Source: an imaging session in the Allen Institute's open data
# Almost within reach: motor cortex cells that keep firing when a reward stalls

In this session a mouse pulled a water spout toward its mouth with the activity of one neuron in its motor cortex. Usually that neuron gave a strong burst and the spout arrived in a rush. Ten times the spout stalled within about a millimetre of its goal before finishing the trip. Those stalls exposed something that fast trials nearly hide. Four other cells, close to silent at rest, switched on when the spout came near and stayed on until the water arrived. They were most active on the rewarded trials where the controlling neuron did worst.

The session also departs from the usual story of rapid learning. The controlling neuron did its job on the very first trial, and ten minutes later it largely stopped. Its bursts stayed full-sized but became rare. Throughout, the cells around it kept a fixed division of labour among waiting, approach, water and the pause afterwards.

## The circuit and the task

The cells lay about 125 micrometres deep in primary motor cortex, in upper layer 2/3, of a one-year-old male mouse. Excitatory neurons in this layer combine sensory and frontal input and pass it to each other and to the deeper cells that send commands out of the cortex. Here they carried GCaMP6s, a slow calcium indicator that brightens when a cell fires. Activity is given below as percent brightening above a cell's baseline.

The experimenter picked 25 cells and made one of them the conditioned neuron. On each trial the spout withdrew and a tone sounded. Whenever the conditioned neuron's brightness crossed a threshold, the spout stepped forward by about 0.7 mm, and brighter signals made it step faster. Nine steps within ten seconds, followed by a lick, earned water. The mouse succeeded on 50 of 74 trials in under 16 minutes.

Every trial, won or lost, ended with a pulse of blue light lasting one to three seconds, during which the cells could not be seen. The records do not say what the light was meant to stimulate. It left no detectable aftereffect on the conditioned neuron after missed trials. About five usable minutes of rest were recorded beforehand, the last third apparently with similar pulses.

In published work with this task, mice raised the conditioned neuron's activity about twofold over 40 trials while most neighbours changed little (Daie and colleagues, 2026, bioRxiv preprint). Unless attributed to other work, the numbers below come from this one mouse on one day.

## Four cells signal that the spout is nearly there

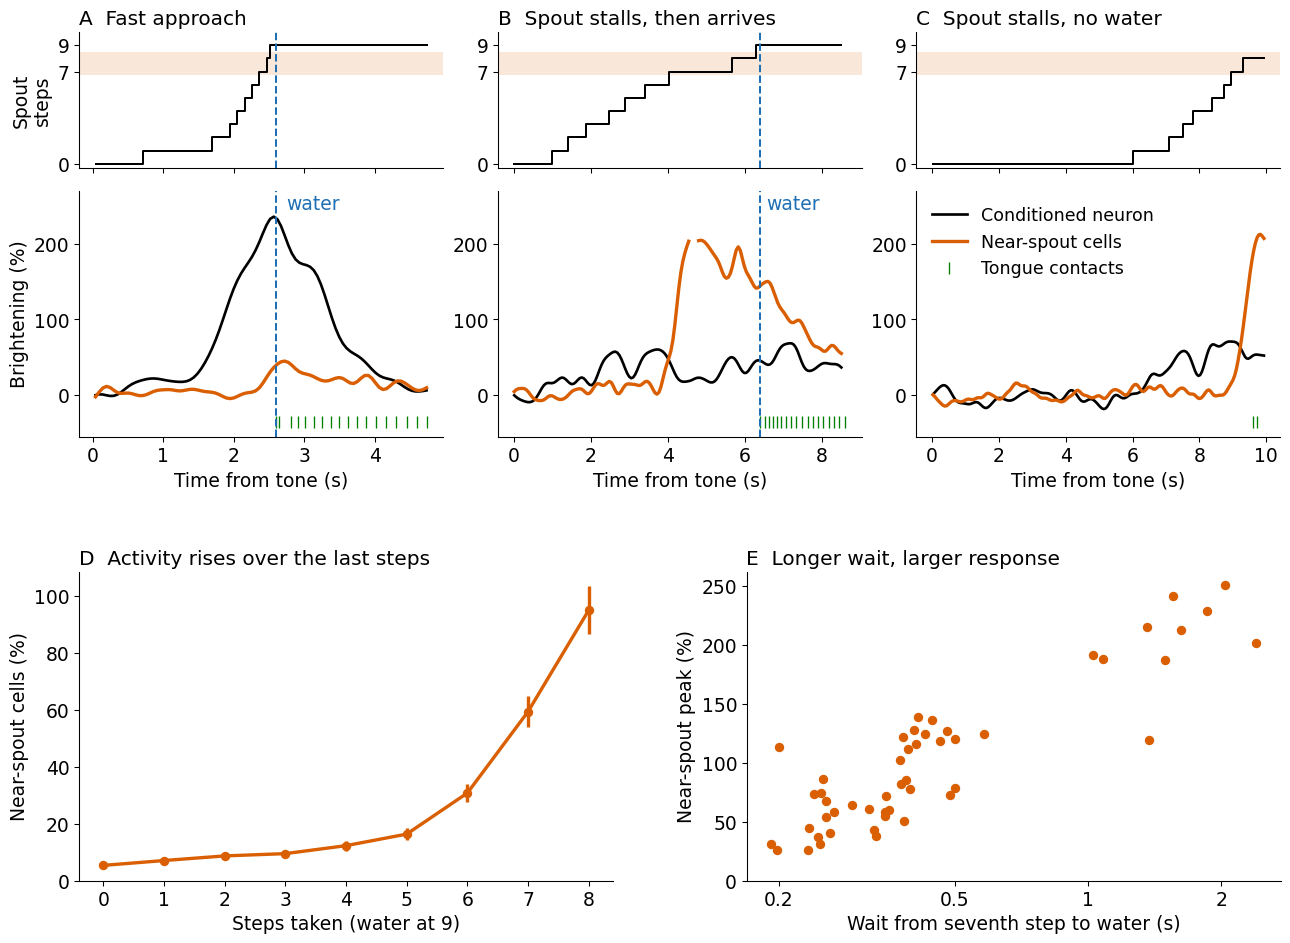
*Three single trials (A–C), with the last two positions before water shaded, and the four cells' mean activity across trials (D, E).*

The four near-spout cells ignored most of the spout's journey. Their mean brightening stayed between 5% and 16% over the first five steps. It then rose to 31% at the sixth, 59% at the seventh and 95% at the eighth. The seventh step leaves the spout about 1.2 mm short of the rewarded position.

On the 40 fast trials, water followed the seventh step by a median of 0.35 seconds, and the cells peaked at 73%. On the ten stalled trials the wait was 1.5 seconds, and they peaked at 207%. The longer the wait, the larger the response (rank correlation 0.84). Much of that growth reflects longer firing, which the slow indicator adds up.

On fast trials alone these could pass for reward cells, since they turned on only about 0.2 seconds before the water. On stalled trials they turned on 1.35 seconds before it. In both cases they typically came on within about 0.2 seconds of the seventh step, though occasionally before it. Nor did they need water. They exceeded 90% on all four missed trials in which the spout took at least seven steps, and on only one of the other 20 misses.

On held-out trials, the spout's recent positions predicted 76% of the variance in their activity before water. Tongue contacts predicted 50%, the conditioned neuron's recent activity 29%, and time since the tone none. Licking as such did not sustain them. Two seconds into drinking they had fallen to about a quarter of their level at reward, although the tongue was still striking the spout nearly seven times a second.

The four are separate cells, with independent frame-to-frame noise. A general glow from the surrounding tissue does not explain them, because weakly modulated cells brightened about equally on stalled and fast trials (19% and 17%). The brain typically shifted sideways by about half a micrometre around reward, although its motion was sampled only every two seconds.

These cells may take part in stretching the tongue toward a target at the edge of its range. On nine of the ten stalled trials the mouse touched the still-dry spout, and the cells led the first touch by about half a second. A nearby part of mouse motor cortex encodes lick direction and is needed for licking to the opposite side (Mayrhofer and colleagues, 2019, Neuron). But licks that hit only air went undetected here, and in the published task a pole on the spout signals its approach through the whiskers. Whisker touch or expectation of water could fit as well.

These cells also ran opposite to the conditioned neuron from trial to trial (rank correlation −0.77), which looks like mutual inhibition. Much of that link can run through the apparatus: a weak burst makes a slow spout, and a slow spout keeps these cells on. A weaker relation (−0.44) remained after allowing for the wait, so inhibition is not excluded.

## The conditioned neuron was recruited from the first trial

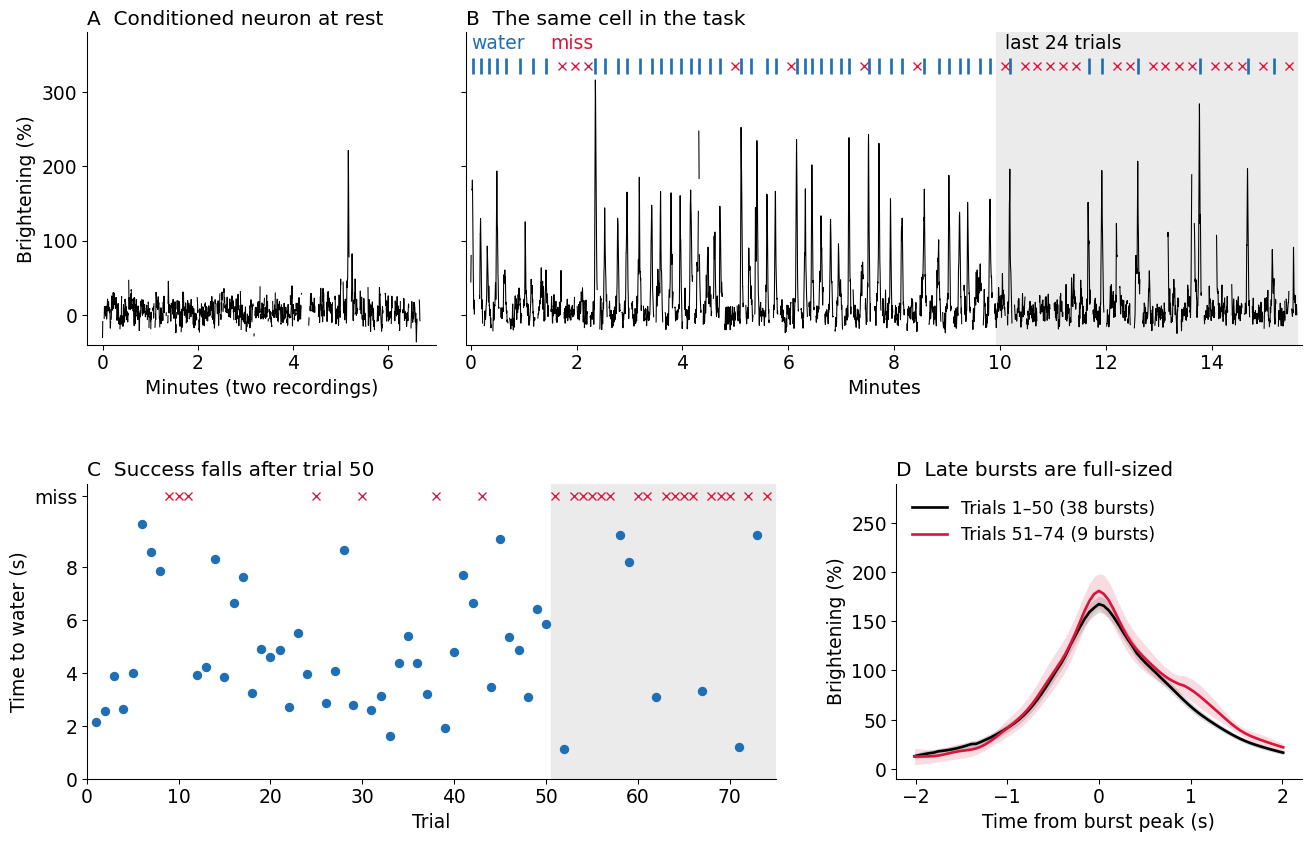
*The conditioned neuron at rest and in the task (A, B), the outcome of each trial (C), and the average burst early and late (D).*

At rest the conditioned neuron gave two bursts in 4.8 minutes, counting any brightening above 80% as a burst. During the first 50 trials it gave 7.7 per minute of trial time. It reached 181% on the first trial, before the day's first reward could have taught it anything.

Bursts lasted about 1.4 seconds at half height. They were not reflexes to the tone. They began a median of 2.6 seconds after it, with the middle half spread from 1.5 to 4.8 seconds.

There was no steady learning curve. The experimenter made the task harder within the first few trials, and the cell faded over trials 5 to 11. After three misses in a row it gave its largest burst of the day, 316%, and then worked reliably. Across the first 40 trials its mean activity showed no clear trend (rank correlation 0.15). Counting only from the slump, it did rise (0.47), which might reflect learning or simply recovery.

The threshold sat close enough to the measurement noise that the spout crept forward even without bursts. Replaying the resting signal through an approximation of the spout's rule gave about five steps per ten seconds, but reached nine in only one of 28 stretches. Noise therefore supplied part of the journey and rarely all of it.

That creep may have helped start the bursts, which followed isolated steps more often than flickers that just failed to move the spout. However, a cell already starting to fire is also more likely to cause a step, and allowing for that left the difference within chance.

The cell probably already belonged to some action or state of anticipation that the task calls up and rest does not. The mouse could then use it at once. Its earlier training is unrecorded, so this may have been learned on previous days.

## Failure came from rarer bursts, not weaker ones

The mouse won 43 of the first 50 trials and only 7 of the last 24, a fall far larger than shuffled trial orders produce (p < 0.001). The conditioned neuron's burst rate fell from 7.7 to 2.6 per minute. The nine late bursts were as large as ever, with a median peak of 194% against 163% early, a difference within chance.

The mouse still took the water when it came. It licked within a median of 0.07 seconds of the spout's arrival late in the session and 0.09 seconds early, and made 26 and 27 licks per rewarded trial.

Fading of the image contributed. The cell's baseline dimmed by 7%, which moved it further from the threshold, and the first step came later (2.5 seconds after the tone, against 1.0). Restoring that brightness in a replay rescued only two to four of the 17 late misses. A replay cannot show, though, whether the mouse tried less because it got fewer encouraging early steps.

The cell evidently kept its ability to burst, and what failed was probably whatever sets a burst off. A reasonable guess is that a partly sated mouse will still drink but is less willing to work. Thirst and arousal were not measured. Nor can the blue light be cleared, since no trial lacked it and the rig lengthened it after slow or missed trials.

## The neighbours keep a fixed order around each reward

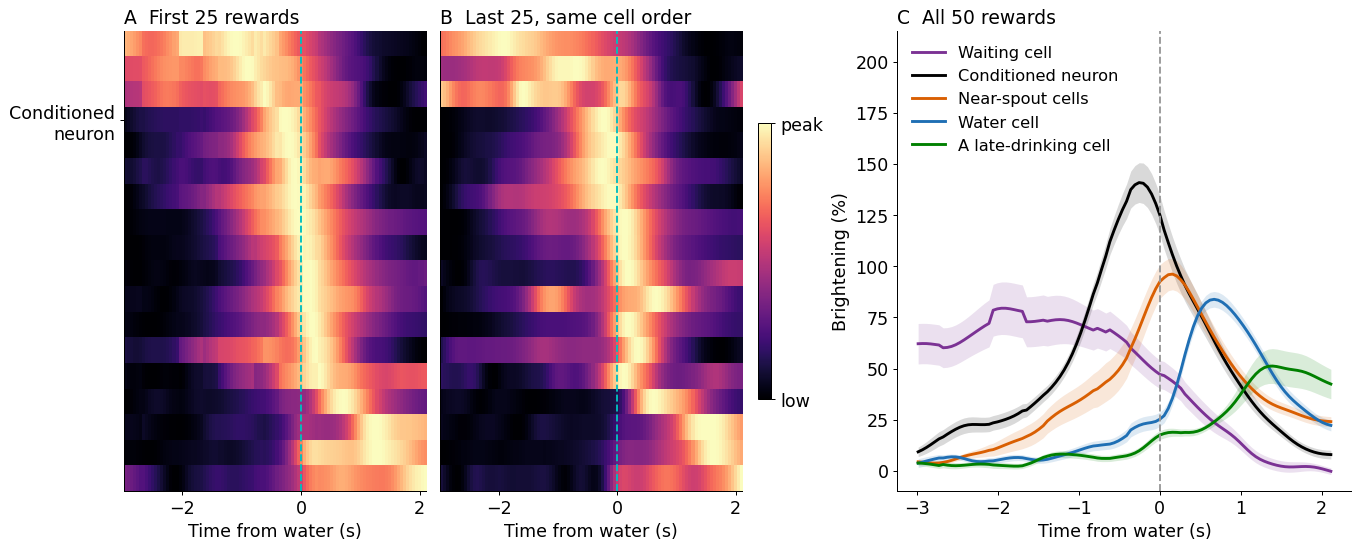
*Each row in A and B is one of 18 cells, scaled to its own peak and ordered by the first 25 rewards. C shows the main kinds of response.*

Activity in 22 of the 25 cells was tied to the time of reward more closely than in time-shifted controls. Eighteen still passed after the glow shared across the field was subtracted. Because the cells were picked by hand, this fraction should not be applied to the layer as a whole.

Three cells peaked first, between 2 and 0.6 seconds before water. The earliest, called the waiting cell here, was active through much of the delay on wins and misses alike. The conditioned neuron peaked 0.26 seconds before water, with three companions 0.1 to 0.15 seconds behind it. The near-spout cells peaked between the moment of water and 0.2 seconds after. Three late cells peaked 1.4 seconds or more into drinking.

One cell marked the water's arrival. It reached half its rise 0.3 seconds after the valve opened, peaked at 0.7 seconds, and rose on 49 of 50 rewards. Unlike the near-spout cells it was indifferent to the wait, peaking at 92% on fast trials and 95% on stalled ones. Touching the dry spout raised it about a third as much. It may follow the feel of water in the mouth, or the switch from reaching to lapping.

Among the 18, the order barely changed between the first and last 25 rewards (rank correlation 0.94). The typical cell's peak moved by 0.13 seconds. Its early and late time courses correlated at 0.95, against 0.51 for time courses taken from different cells.

This need not be a chain in which each cell triggers the next. When the spout stalled, the near-spout cells stretched their activity and the water cell waited for the water. Each group is more probably driven by its own event, with the task putting those events in order.

## Each trial leaves its mark on the circuit for seconds

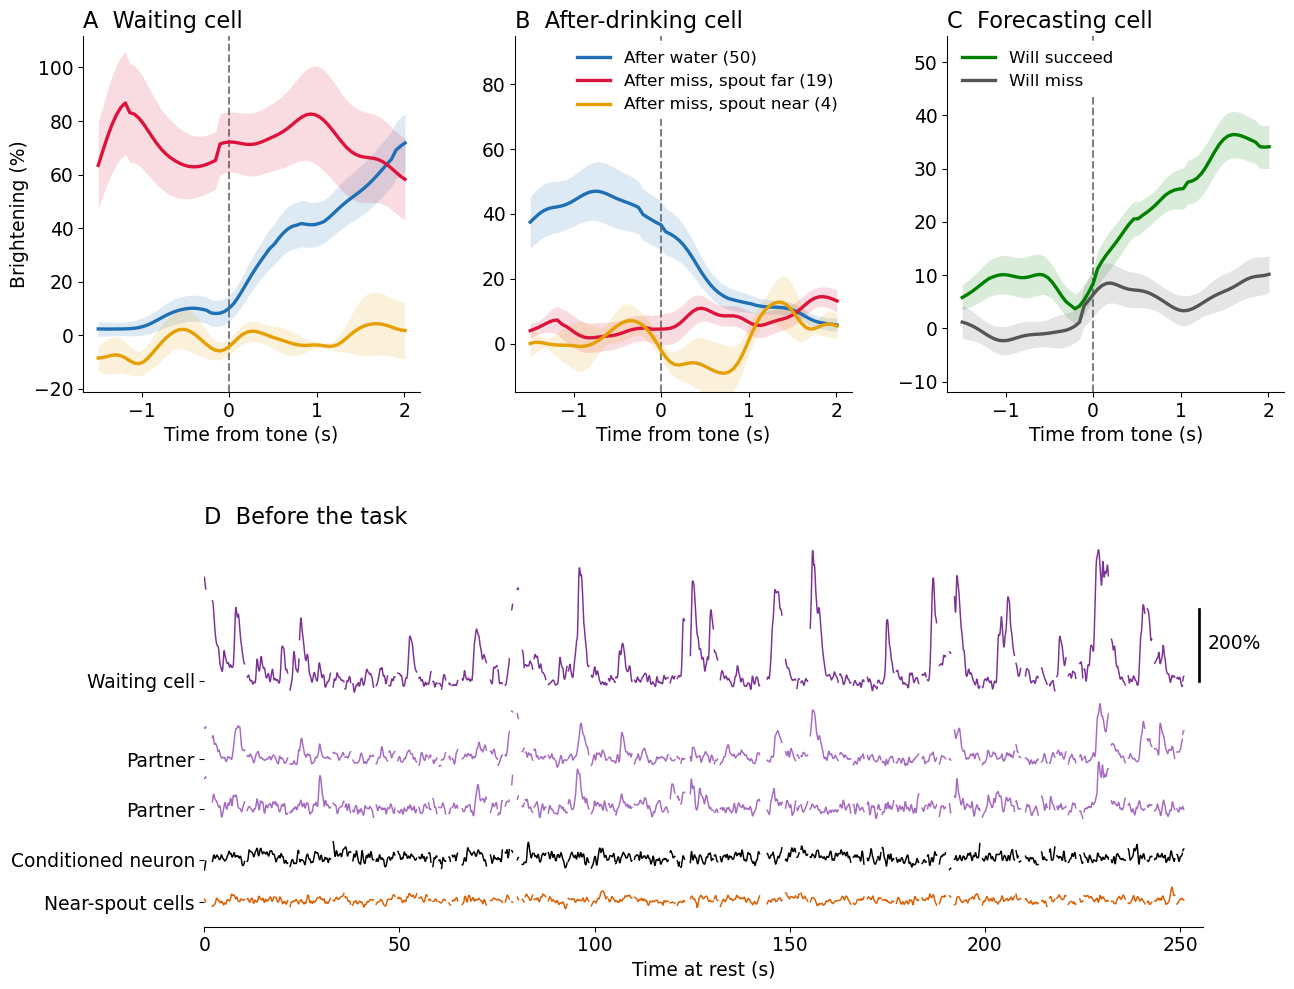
*Activity around the tone, split by how the previous trial ended (A, B; trial counts in brackets) or by the coming outcome (C), and activity at rest (D). Breaks in the resting traces are missing frames.*

The main bout of licking ended about 3.3 seconds after water, and the next tone came at about 6.8 seconds. The circuit had not reset by then. Just before the tone, two after-drinking cells stood at 41% and 25% if the last trial had been rewarded, and at 3% and 4% if it had not. The waiting cell did the reverse: 6% after water and 60% after a miss.

From that moment alone, the 25 cells revealed the previous outcome with 87% accuracy on held-out trials, against 56% for shuffled outcomes. The contrast appeared both early and late in the session, and it persisted when the tongue had not touched the spout for two seconds. The blue light followed both outcomes, so the light alone cannot account for it.

Not all of this is due to water, because a win also leaves the spout at the mouth. After the four misses that ended with the spout near, the waiting cell was just as silent (−4%, against 76% after other misses), and the weaker after-drinking cell reached 22%. Of the three, only the stronger after-drinking cell seemed to need the water itself.

Within about two seconds of the next tone, the after-drinking cells shut down and the waiting cell climbed back from its low after water. When the spout had ended far away it was already on and changed little. Its apparent response to the tone is thus better read as a return to waiting.

Daie and colleagues interpret activity lasting from reward to the next trial as preparation, because more of it preceded faster trials. In these few cells it did not, and the population did not predict whether the coming trial would succeed (53% accuracy). Swallowing, mouth movements or the feel of the nearby spout could sustain it instead.

## One cell's early activity foreshadows success

Once the trial had begun, one of the early-peaking cells did predict its outcome. Between 0.3 and 1.5 seconds after the tone, it brightened by 25% on trials that would succeed and 4% on trials that would fail. This comparison leaves out the quickest wins, so the water was at least a second away and typically about three.

Given one win and one miss, this cell ranked them correctly 80% of the time. The conditioned neuron managed 60% in the same window. The result held after allowing for the search through 25 cells, the previous outcome and the late decline (p of about 0.001 or less). It did not predict how quickly a win would come.

Part of this forecast probably echoes the spout. Simply counting the steps already taken also scored 80%, and the cell brightened by about 11 percentage points after an isolated step. It still added information among trials with similar step counts (p = 0.007). But among the 31 trials in which the spout had not yet moved, its accuracy fell to 70%, short of significance.

The cell may combine the feel of early progress with the mouse's engagement in this particular trial. Nothing here shows that it drives the conditioned neuron.

## Rest contains the waiting cell's activity but not the reward sequence

Before the task, the dominant event among these cells was a large burst in the waiting cell, about eight times a minute. Two partners joined it, with correlations of 0.59 to 0.77 across the two rest recordings. During the task both correlations fell to 0.35, and one partner became a companion of the conditioned neuron.

The resting events did not resemble the pattern that precedes water (correlation across cells −0.06). The near-spout cells correlated with each other at 0.53 to 0.82 during the task, but at rest their mean never exceeded 42%. Rest alone would have given no hint that they form a group.

Six cells had no clear role in the task, and at least one of them seemed to be switched off by it. That cell gave 30 events during rest, none during the first 50 trials, and five during the last 24. The count is small, but it fits a circuit drifting back toward its resting state as performance failed.

The resting bursts may accompany fidgets or brief arousals that recur while the mouse waits for the spout. The near-spout and drinking cells seem instead to need input that only a nearby spout provides. On this reading the mouse succeeded by entering a sequence of states that its cortex already had, and the conditioned neuron earned water because it happened to fire in one of them.

